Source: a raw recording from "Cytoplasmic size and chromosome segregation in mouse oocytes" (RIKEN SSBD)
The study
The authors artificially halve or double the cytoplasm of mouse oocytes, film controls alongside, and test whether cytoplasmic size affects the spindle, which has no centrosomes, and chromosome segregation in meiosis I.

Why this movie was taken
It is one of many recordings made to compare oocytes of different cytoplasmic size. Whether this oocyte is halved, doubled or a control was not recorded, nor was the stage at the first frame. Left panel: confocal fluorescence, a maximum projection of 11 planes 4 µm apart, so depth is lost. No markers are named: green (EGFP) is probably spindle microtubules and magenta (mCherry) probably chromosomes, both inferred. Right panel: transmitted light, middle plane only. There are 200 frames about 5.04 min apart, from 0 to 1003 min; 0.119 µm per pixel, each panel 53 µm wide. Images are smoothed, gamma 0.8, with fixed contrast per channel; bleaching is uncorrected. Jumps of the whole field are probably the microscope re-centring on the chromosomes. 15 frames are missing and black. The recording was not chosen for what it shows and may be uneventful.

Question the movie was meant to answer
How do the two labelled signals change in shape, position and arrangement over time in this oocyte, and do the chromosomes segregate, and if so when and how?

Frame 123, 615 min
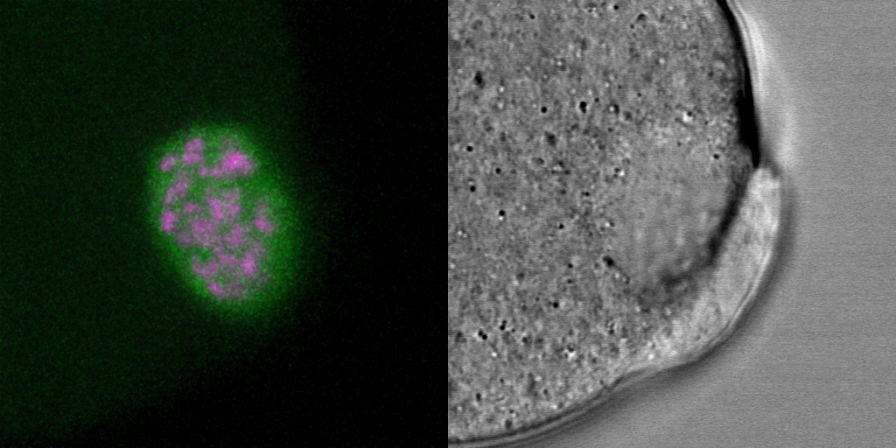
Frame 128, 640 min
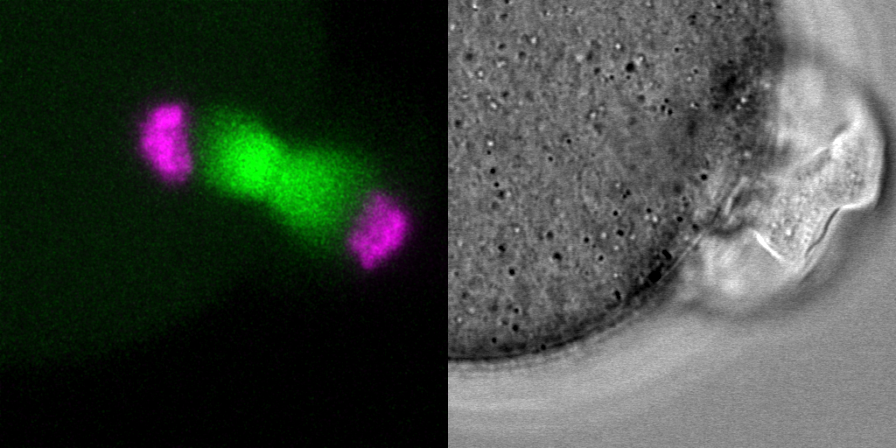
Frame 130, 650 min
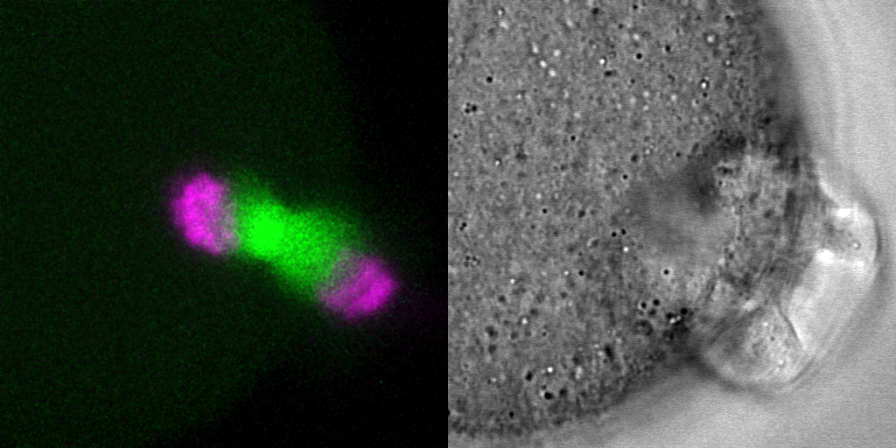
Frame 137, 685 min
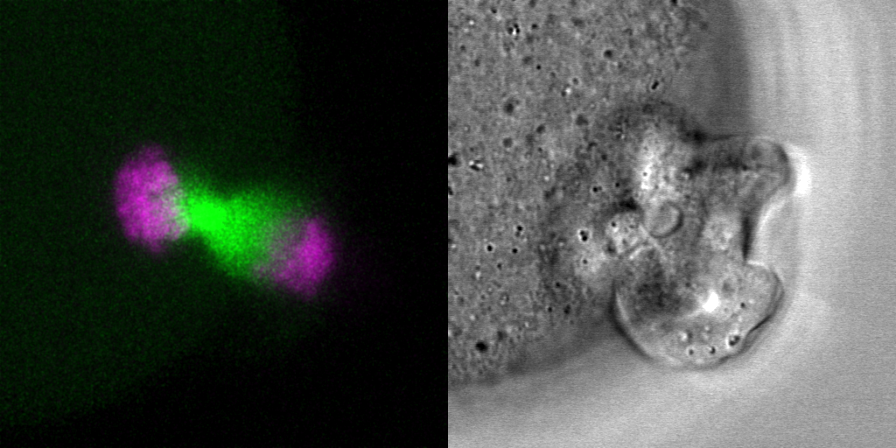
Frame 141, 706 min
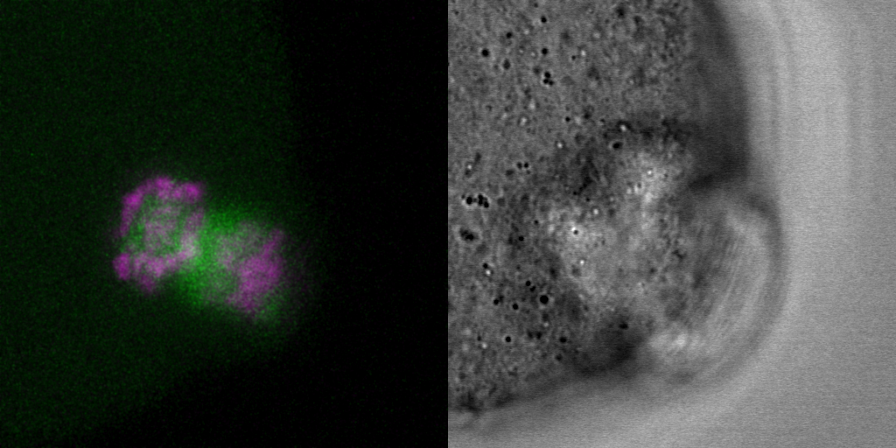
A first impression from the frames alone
The oocyte-side arm of the telophase spindle shortens about twofold while the polar-body arm barely changes. Seen: at 640 min the waist lies near the middle, roughly 13-14 µm from each set. At 650 min the oocyte-side distance is about 9 µm and by 685 min about 7 µm, whereas the polar-body side stays near 11 µm (my estimates from the close-ups). Logic: tilt of a straight spindle shrinks both arms in proportion, so the tilt explanation in the notes for the fall from 27 to 20 µm is incomplete. Inference: the inner half truly shortened, the ring slid toward the oocyte set, or the axis bent at the neck. This could help place the ring so that the polar body keeps most of the midzone microtubules.

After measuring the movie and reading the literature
Tilted telophase spindle looks shortened on one side
In one dividing mouse egg the inner half of the spindle appears to shrink to half its length, but the likeliest reason, not provable without depth, is that the spindle tips out of the flat image while its waist also shifts modestly towards the egg, a shift seen in two of three neighbouring movies.

When a mouse oocyte divides in meiosis I, a ring cuts the spindle to separate a tiny polar body from the egg. The first reader noticed that, once the waist forms, the egg-side half seems to shrink about twofold while the polar-body half hardly changes.

The deciding test, depth coordinates, cannot be run on maximum projections, so what follows about tilt is inference. The projection itself could have produced most of the effect.

What is seen is real in the image. In this one event the arms go from 13.9 and 13.8 µm at 640 min to 6.9 and 12.0 µm at 685 min. The first reader is right that tilting a straight spindle with a central waist would keep the arms equal.

Tilt is nonetheless the likeliest main cause. The sets approach by 7 µm within ten minutes and the plates turn face-on, while the polar body comes to overlie the oocyte outline. In two other movies the sets stay about 28-31 µm apart. In those two of three oocytes the waist also starts central and drifts towards the egg set, to a ratio near 0.77. In one the polar-body arm lengthens; in the other the egg-side arm shortens. That ratio plus a single tilt of 44-51° fits the egg-side arm from 650 to 675 min to within 0.7 µm.

Several measurements do not help this reading. A single tilt misses the last frames (685-695 min) by 1.3-2.3 µm. An extra hinge in depth would absorb this, but plate shape gives no sign of it. Oocyte-edge focus worsens before the distance falls. Green overlap with the chromosomes rises, but contraction would do that too. One of the two reference oocytes may itself tilt slightly late on.

The third other oocyte goes the opposite way: its polar-body arm falls from 12.8 to 3.5 µm and its egg-side arm only from 14.2 to 9.1 µm, around a cone that looks end-on. So projected shortening is not confined to the egg side; strict twofold egg-side shortening repeats in none of three.

The claim I keep is narrow: in one oocyte, a strong projected asymmetry, probably tilt on top of a modest neck shift seen in two of three others. Why the neck shifts, and whether it affects the polar body's share of midzone microtubules, is untested. The nearest paper opened, PMC10654508, already reports egg-side versus polar-body-side microtubule asymmetry in telophase I; PMC7341875 finds the furrow halfway at furrowing. Only the later arm lengths might be new. The source abstract is silent. Original z-stacks would decide: true arms near 12-13 and 16-17 µm support this account, an egg-side arm near 7 µm refutes it.

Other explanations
1) True twofold contraction of the inner half: about 8%. For: projected 13.9 to 6.9 µm, and whole-spindle contraction is not excluded in this copy. Against: rescaled to a 29 µm spindle (assumed length) the arm is 14.5 at f128, 11.9 at f135, 10.6 at f137, and 0 of the 2 movies without a length drop show it. 2) Neck sliding towards the oocyte set as main cause: about 10%; as a contributor about 70%. For: ratio about 0.92-0.98 falling to about 0.71-0.83 in L14 and L23 (last usable values f110 0.83, f115 0.83). Against as main cause: it cannot lower total distance. 3) In-plane bend: about 2%; 4-15°. 4) Hinge in depth, unequal tilt: about 50% as a contributor at f136-139. For: L13 shows one arm shrinking faster (PB 12.8 to 3.5 µm, oocyte 14.2 to 9.1) around an end-on-looking cone. Against: plate aspect in the main movie does not differ between sets. 5) Uniform tilt of equal arms: excluded (f137 would be 9.4/9.4). 6) Neck displaced by saturation or by the wide PB cone covering it in projection: about 10% as main cause of the late residual.

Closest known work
Nearest: PMC10654508 (opened at matching passages), mouse oocyte midbody cap. Same: telophase I midzone microtubules differ between egg side (ball) and PB side (socket), lost when division is forced symmetric. Differs: no arm lengths in the passages read. PMC7341875 (opened): furrow about halfway along the control MI spindle, as in our f126-128; measured at furrowing, not later. PMC6168559 (opened): post-anaphase spindle migration, spindle length and midzone width; no late arm asymmetry in the passages read. PMC8448345 (opened): 3D-tracked spindle rotation in meiosis II. PMC7253481 (opened for a source citation only): not informative. Left as possibly new: only the late unequal arm lengths in 2 of 3 other oocytes.

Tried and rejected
A single-threshold half-maximum neck detector was unstable in f124-126 and was replaced by a multi-threshold median. Peak green position rejected for saturation. Whole-panel transmitted-light sharpness did not separate frames; a local oocyte-edge measure did fall but before the distance fell. Green overlap with the sets rejected as a discriminator, since contraction also raises it. Uniform tilt of equal arms rejected. Late frames with inconsistent necks: L14 f111-112 (ratio 1.24, 0.92) and L23 f116 (0.67 in a check, 0.95) were left out, and main f139 rests on one threshold; L23 f115 is in the trend and model despite a 3.9 µm threshold spread.

